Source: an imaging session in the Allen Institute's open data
# A dendrite with no activity sensor shows the brain jolting, pulsing and dimming

The clearest direction preference in this recording from visual cortex belongs to the position of the brain. About every five seconds the tissue jolted sideways by a micrometre and slid back. Gratings drifting one way made a jolt about twice as likely in the next second, while the same bars drifting the opposite way did not. With the jolts came what appears to be a faster pulse and, a second or two later, a dimming of the dendrites under the microscope.

The dimming is easy to see because the dendrites carried no sensor of their own activity. The session notes describe the animal as an "EGFP mouse". EGFP is a green fluorescent protein that glows whether or not its neuron is active, so the session was presumably a control for experiments with activity sensors. It says nothing about what this neuron computes. It does show the surroundings in which the neuron works: tissue that seems to shift with the body, beat with the heart and darken as if filling with blood. All measurements come from twenty minutes in one mouse.

## The tissue and the experiment

Layer 1, the outermost sheet of cortex, holds few cell bodies. It is mostly axons and the upper branches of pyramidal neurons, whose spines receive input from the thalamus and from other cortical areas. The surface arteries and veins run just above it. Light from a layer 1 dendrite must pass these vessels on its way out, and haemoglobin absorbs green light strongly.

The mouse was a 14-week-old wild-type male, head-fixed on a running disc, three weeks after virus injections into primary visual cortex. A fast two-photon microscope followed ten pieces of dendrite, roughly 300 µm in all, in two planes 43 and 54 µm deep. The records assign both planes to one neuron. Its spines and the depth of its branches suggest the tuft of a pyramidal cell. Brightness was measured about 140 to 180 times a second, for the branches as a whole and at 41 small spots picked automatically as candidate synapses. The microscope also tracked how the tissue moved.

The mouse watched full-field gratings drift in eight directions, for 2 s each with 1 s between them. Every direction, and a blank, appeared 40 times in shuffled order. A little screen light reached the microscope's red detector and raised its signal by 2.5% within about 10 ms of grating onset, which confirms the timing and suggests that gratings also brightened the screen. The corresponding step in the green signal was under 0.1% and indistinguishable from zero. No record of running, pupil or heart was available, so everything said below about the body is inferred from the brain's motion.

## The spots flicker, but not as synapses do

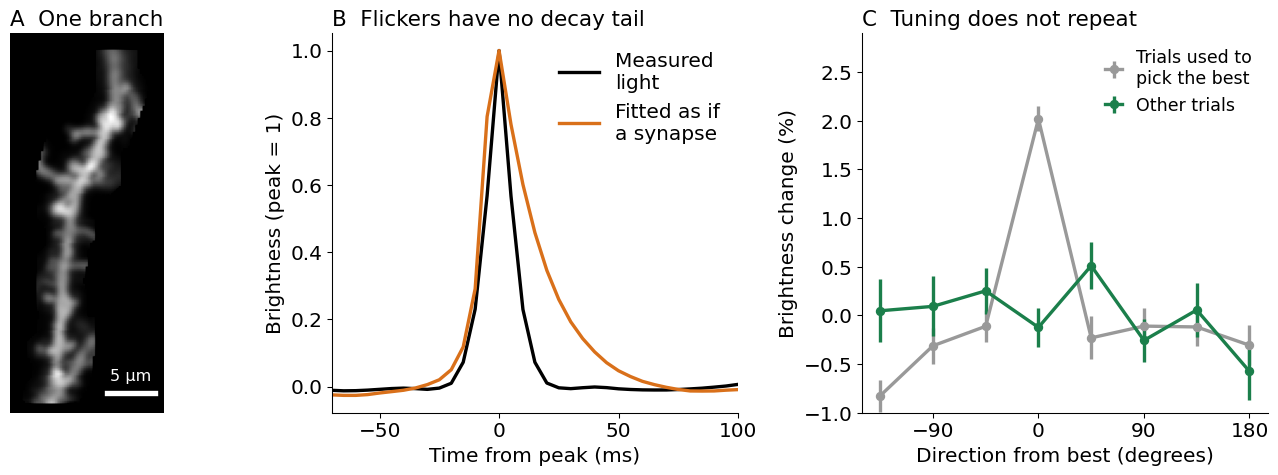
At first sight the spots look busy. A typical one produced 1.5 sharp flickers a second, each reaching nearly three times its mean brightness. A real burst of glutamate or calcium rises quickly and decays more slowly, because the sensor takes time to let go. These flickers were symmetrical in time, standing at 23% of their peak both 10 ms before it and 10 ms after. They gained a tail only when fitted with the shape expected of a synapse (panel B).

The dimmer the spot, the larger its relative fluctuations, which scaled with brightness to the power −0.43. The random arrival of photons predicts −0.5. Different spots flickered independently, with a median correlation near zero. The flickers are almost certainly photon noise.

Nor did the spots prefer a direction while the grating was on. One of 41 passed a test at the 5% level, where chance would give two. A spot's best direction stood out by 2.0% in the trials used to choose it, and by −0.1 ± 0.2% in the other trials (panel C; ± and error bands are standard errors throughout). No spot reliably marked the instant a grating began or ended, or followed its two cycles a second. An artificial 10% response to one direction was detectable at 39 of the 41 spots, so tuning of that size would not have been missed. This is the expected result for EGFP, and it does not mean that the synapses were silent.

## The brain jolts every few seconds

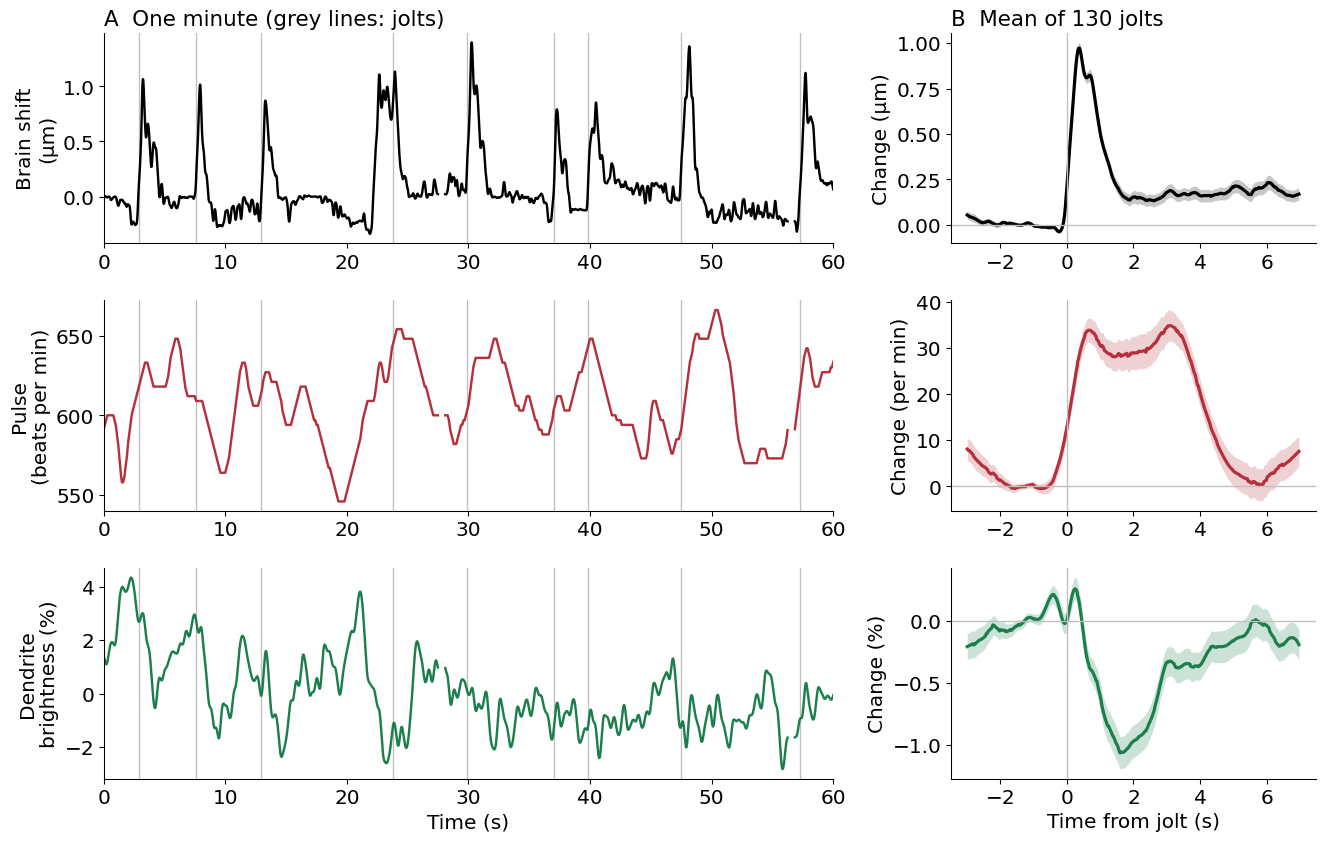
The tissue made 209 brief sideways excursions, 10.6 a minute, sometimes in quick runs. They were strikingly alike. The median jolt moved the dendrites 1.2 µm, about the length of a spine, and the middle half of all jolts lay between 1.0 and 1.4 µm. A jolt peaked in about a third of a second and stayed above half its height for 0.75 s. The movement ran mostly along one axis, and the two planes moved together (correlation 0.94).

Jolts did not need a stimulus. Eleven occurred in the one minute recorded before the first grating and after the last, the same rate as in the rest of the session.

The probable cause is fidgeting. The skull is clamped, but the brain is soft and can shift inside it when the animal tenses or changes posture, and the clamp itself may give a little. Video studies of head-fixed mice describe a stereotyped fidget that recurs during passive viewing (Ramadan and colleagues, eNeuro, 2022). The jolts have the right character, but which muscles produced them is unknown, and short steps on the disc could look the same.

## The pulse quickens after jolts

Between jolts the tissue trembled by a few hundredths of a micrometre, about ten times a second. The frequency wandered, staying between 9.2 and 10.8 Hz for nine tenths of the session, and estimates from the two planes rose and fell together (rank correlation 0.72). A machine vibration would be expected to hold its frequency. The median of about 605 cycles a minute is a plausible heart rate for a resting mouse, so the tremor is very probably the arterial pulse.

Across the 130 isolated jolts, those that came more than 4 s after the previous one, the pulse rose by 30 ± 3 beats a minute. None of 1,000 random shifts in time gave a change even a third as large. Counting all jolts, some of which began with the pulse already high, the rise was about 18. The pulse stayed high for about 3.5 s, well after the tissue had settled, so the jolt was not simply disturbing the measurement. It was back to its earlier rate by 5 to 6 s. Gratings as a group did not change it detectably more than blanks did (p = 0.35).

A jolt is therefore more than a mechanical bump. The likely mechanism is the usual coupling of movement to the autonomic system, in which the command that engages the muscles also speeds the heart. This mouse seems to have passed through a small episode of arousal about ten times a minute.

## One range of directions provokes early jolts

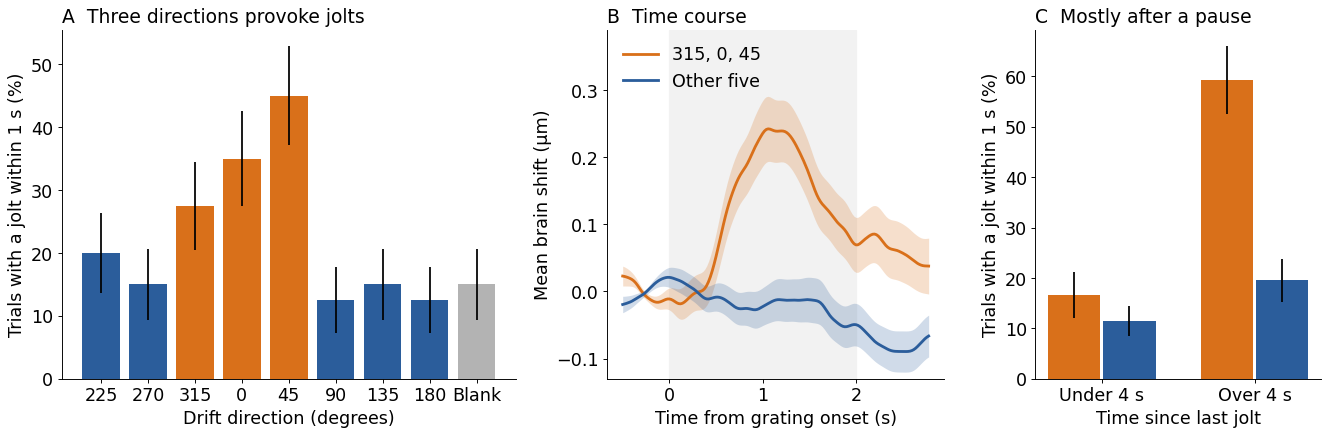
Three neighbouring directions, 315, 0 and 45 degrees, were followed within a second by a jolt on 36% of trials (43 of 120). The other five directions gave 15% (30 of 200), as did the blank (6 of 40). The eight directions differed more than shuffled labels allow (p = 0.002 to 0.02, depending on how a jolt is defined), a test that does not depend on picking out the three. Jolts after those three directions began a median of 0.56 s into the grating.

The excess was confined to that first second. Over the full two seconds a jolt began on about 47% of trials with the three directions and 28% with the other five. Blanks reached about 40%, through a cluster of late jolts that may be chance. The three directions may therefore hasten jolts more than add to them.

The preference concerned the direction of motion and not the tilt of the bars. The 0 degree grating was followed within a second by a jolt on 14 of 40 trials, and the same bars drifting the opposite way on 5 of 40. The three directions led in both halves of the session, with 38% against 13% early and 33% against 17% late. The mean displacement of the tissue showed the same preference in each plane, without any counting of jolts. In the second before a grating appeared, jolts bore no relation to the coming direction (p = 0.39).

The grating changed the chance of a jolt and hardly changed its size, which was about 1.2 µm either way. The recent past mattered too (panel C). When more than 4 s had passed since the last jolt, the three directions drew a new one on 59% of trials, against 20% for the others. Sooner than that, the figures were 17% and 12%. Jolts in general grew likelier with waiting, from about 0.2 a second soon after the last one to 0.4 a second after 8 s, and it is not established that the pause made direction itself more potent. One reading is that an urge to move builds over seconds and that the right visual motion tips it over.

Ramadan and colleagues found that mice fidget more during drifting gratings than during other stimuli, and proposed an innate avoidance response. Another study, however, saw no brain movement driven by visual stimuli (Yogesh and colleagues, eLife, 2025). The present mouse suggests that direction matters. One guess is that wide-field motion in one direction signals that the body is slipping, and that direction-selective pathways from retina to midbrain and brainstem call up a postural correction. Visual cortex need not be involved. The records do not say whether 0 degrees meant forward or backward motion for the animal.

## The dendrites dim after a jolt

The branches as a whole lost 0.9 ± 0.1% of their brightness between 1 and 2.5 s after an isolated jolt (0.7% counting all jolts), by the same amount in both planes. The dimming was deepest at 1.6 s, when the tissue had largely slid back, and was gone by about 5 s (second figure, bottom right). At least three quarters of it remained after allowing for the measured sideways and vertical movement.

That delay suits blood vessels. Other work, mostly in somatosensory cortex, shows that even brief twitches and postural adjustments produce a robust vascular response, and that movement-evoked dilation depends on local neural activity and not on the faster heartbeat (Zhang and colleagues, Neurophotonics, 2022). In mice expressing plain GFP, Yogesh and colleagues found that neurons appear dimmer when nearby vessels widen. The likely chain here is that a fidget activates the cortex, arteries dilate, and the extra blood absorbs some of the dendrite's light.

No vessel was measured, and one published result points the other way. In the GFP study, layer 2/3 cells in visual cortex brightened by about 1% when running began. A brief fidget may differ from running, or layer 1 from the cell bodies beneath it.

Jolts are also only part of the story. The two planes shared slow swings in brightness of about 1%, over periods of 2 to 30 s (correlation 0.79). In held-out data, jolts predicted 15% of the variance of these swings and gratings 4%. Most of it remains unexplained.

## Gratings leave a faint, late dimming and a shift in depth

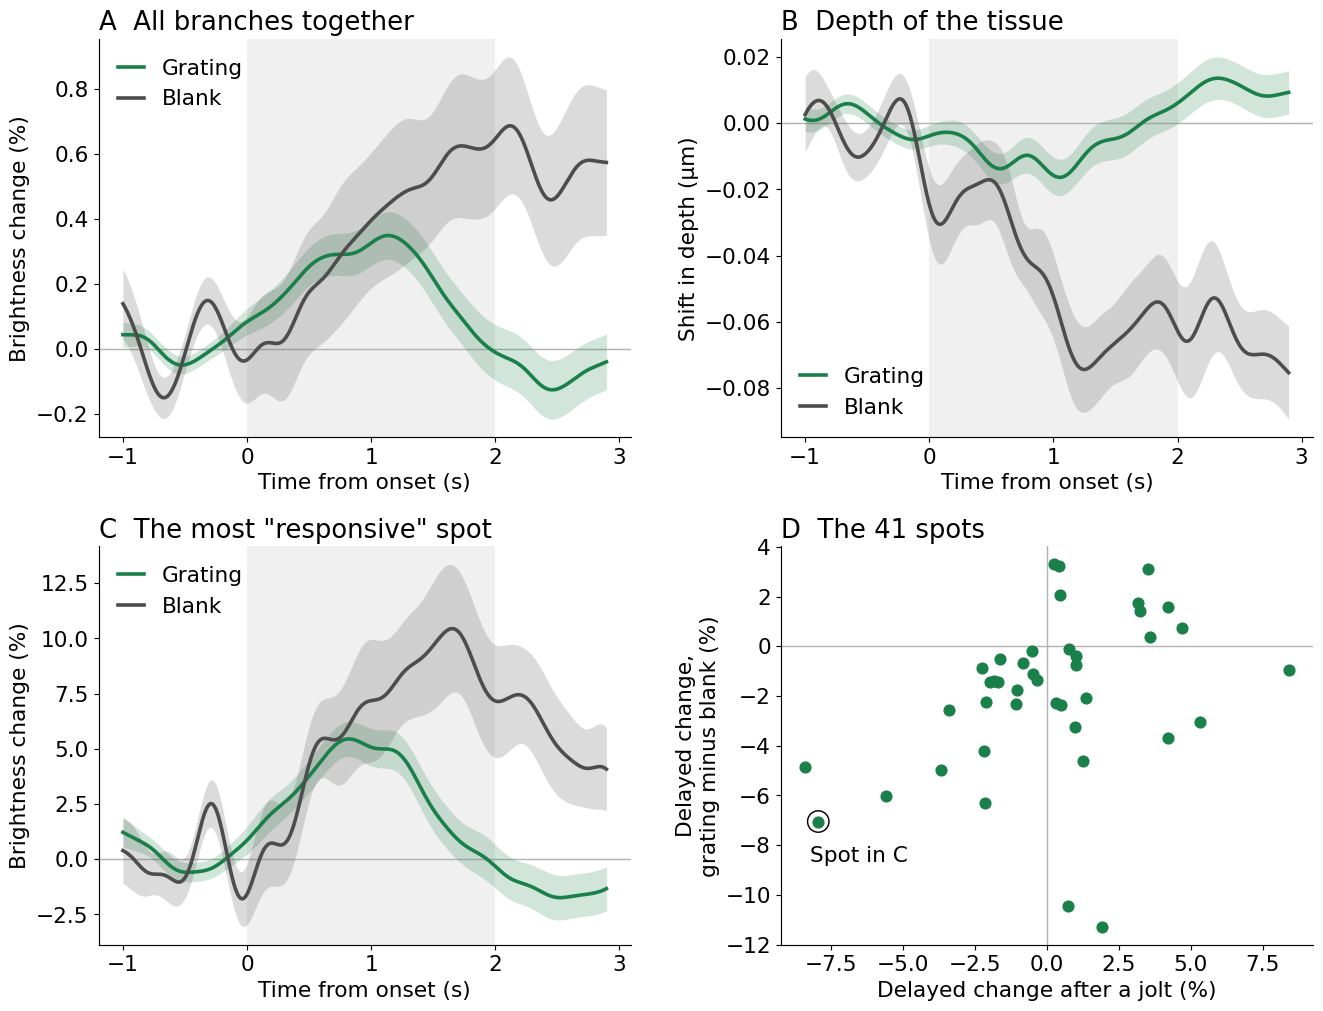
The branches brightened slightly during the first second of a grating, which could pass for a visual response. They brightened just as much during a blank (panel A). The two cases parted only after that second. With a blank the dendrites went on brightening, and with a grating they turned and dimmed. In the second after the grating ended they were 0.7% dimmer than after a blank (p = 0.01), and both planes and both halves of the session showed a similar gap.

The tissue also sat at a slightly different depth after a grating than after a blank (panel B). The gap was only 0.08 µm, taking the tracker's depth readings as micrometres, but it was more reliable than the dimming (p < 0.001). It was the same in both planes and both halves of the session, and jolts did not account for it.

One reading is that each grating calls up blood with a lag of a second or two, and that the swelling vessels both absorb light and nudge the tissue. Because gratings came every 3 s, each would arrive while the tissue was recovering from the last, and that recovery would appear as an early rise. The blank would let the recovery run on. Yogesh and colleagues likewise saw GFP dim during gratings in layers 2/3 and 5.

This dimming is less secure than the dimming after jolts. It held at 0.6% once jolts were allowed for, and the three provoking directions dimmed the branches no more than the others. But about half of it went with the change in depth, and the remaining 0.4 ± 0.2% could not be told from zero, so absorption by blood cannot be separated here from a change of focus. Among trials with no jolt nearby the dimming was absent (+0.1 ± 0.4%), although only 13 blanks qualified.

## Some spots swing far more than the branches, in either direction

One spot, on the flank of a thin side process, looked like a convincing visual synapse. It brightened by 3.3 ± 0.6% during gratings, far beyond chance. Yet it brightened by 6.6 ± 1.6% during blanks (panel C), and it lost 8% of its light after a jolt. Its average responses resembled the slow signal of the whole field, roughly ten times enlarged.

It was not alone. Between 1 and 2.5 s after a jolt, nine spots dimmed reliably and seven brightened, with changes from −8% to +8%. The pattern across spots repeated in the two halves of the jolts (correlation 0.82). Five spots were reliably dimmer after gratings than after blanks, by 5 to 11%. Spots that dimmed after jolts tended to dim after gratings too (panel D; rank correlation about 0.4), but too loosely to establish a shared cause, and the two that dimmed most after gratings barely changed after jolts.

A uniform veil of blood cannot dim one spot and brighten another, but a small movement can. Of the 41 spots, 36 lay on the dim edge of a branch or spine, where a slight shift would carry a bright process into or out of the measured spot or the plane of focus. The tail of the jolt could supply that shift, or swelling vessels could deform the tissue. Both are guesses, and such deformation might also contribute to the dimming of the whole field.

One loose end remains. In the second after a grating ended, the spots taken together did depend weakly on its direction (p = 0.003), though no single spot was more than marginal once the number tested was allowed for. The pattern did not match the spots' responses to jolts, but it weakened when tissue position was allowed for (p = 0.03). That and its late timing suggest a vascular or mechanical origin, but its cause is not established.

## What this mouse shows

In this animal a drifting grating seems to have acted on the body as well as the eye. One range of directions prompted a stereotyped movement of the brain, and such movements came with seconds of faster pulse and altered light from layer 1. Ramadan and colleagues found that fidgets bring neural activity of their own across the visual areas, although without changing the neurons' visual responses. If other mice share this preference, part of what looks like a late, direction-selective visual response in a passively watching animal could be a response to the animal's own movement. A recording with an activity sensor and a camera on the body could test that.

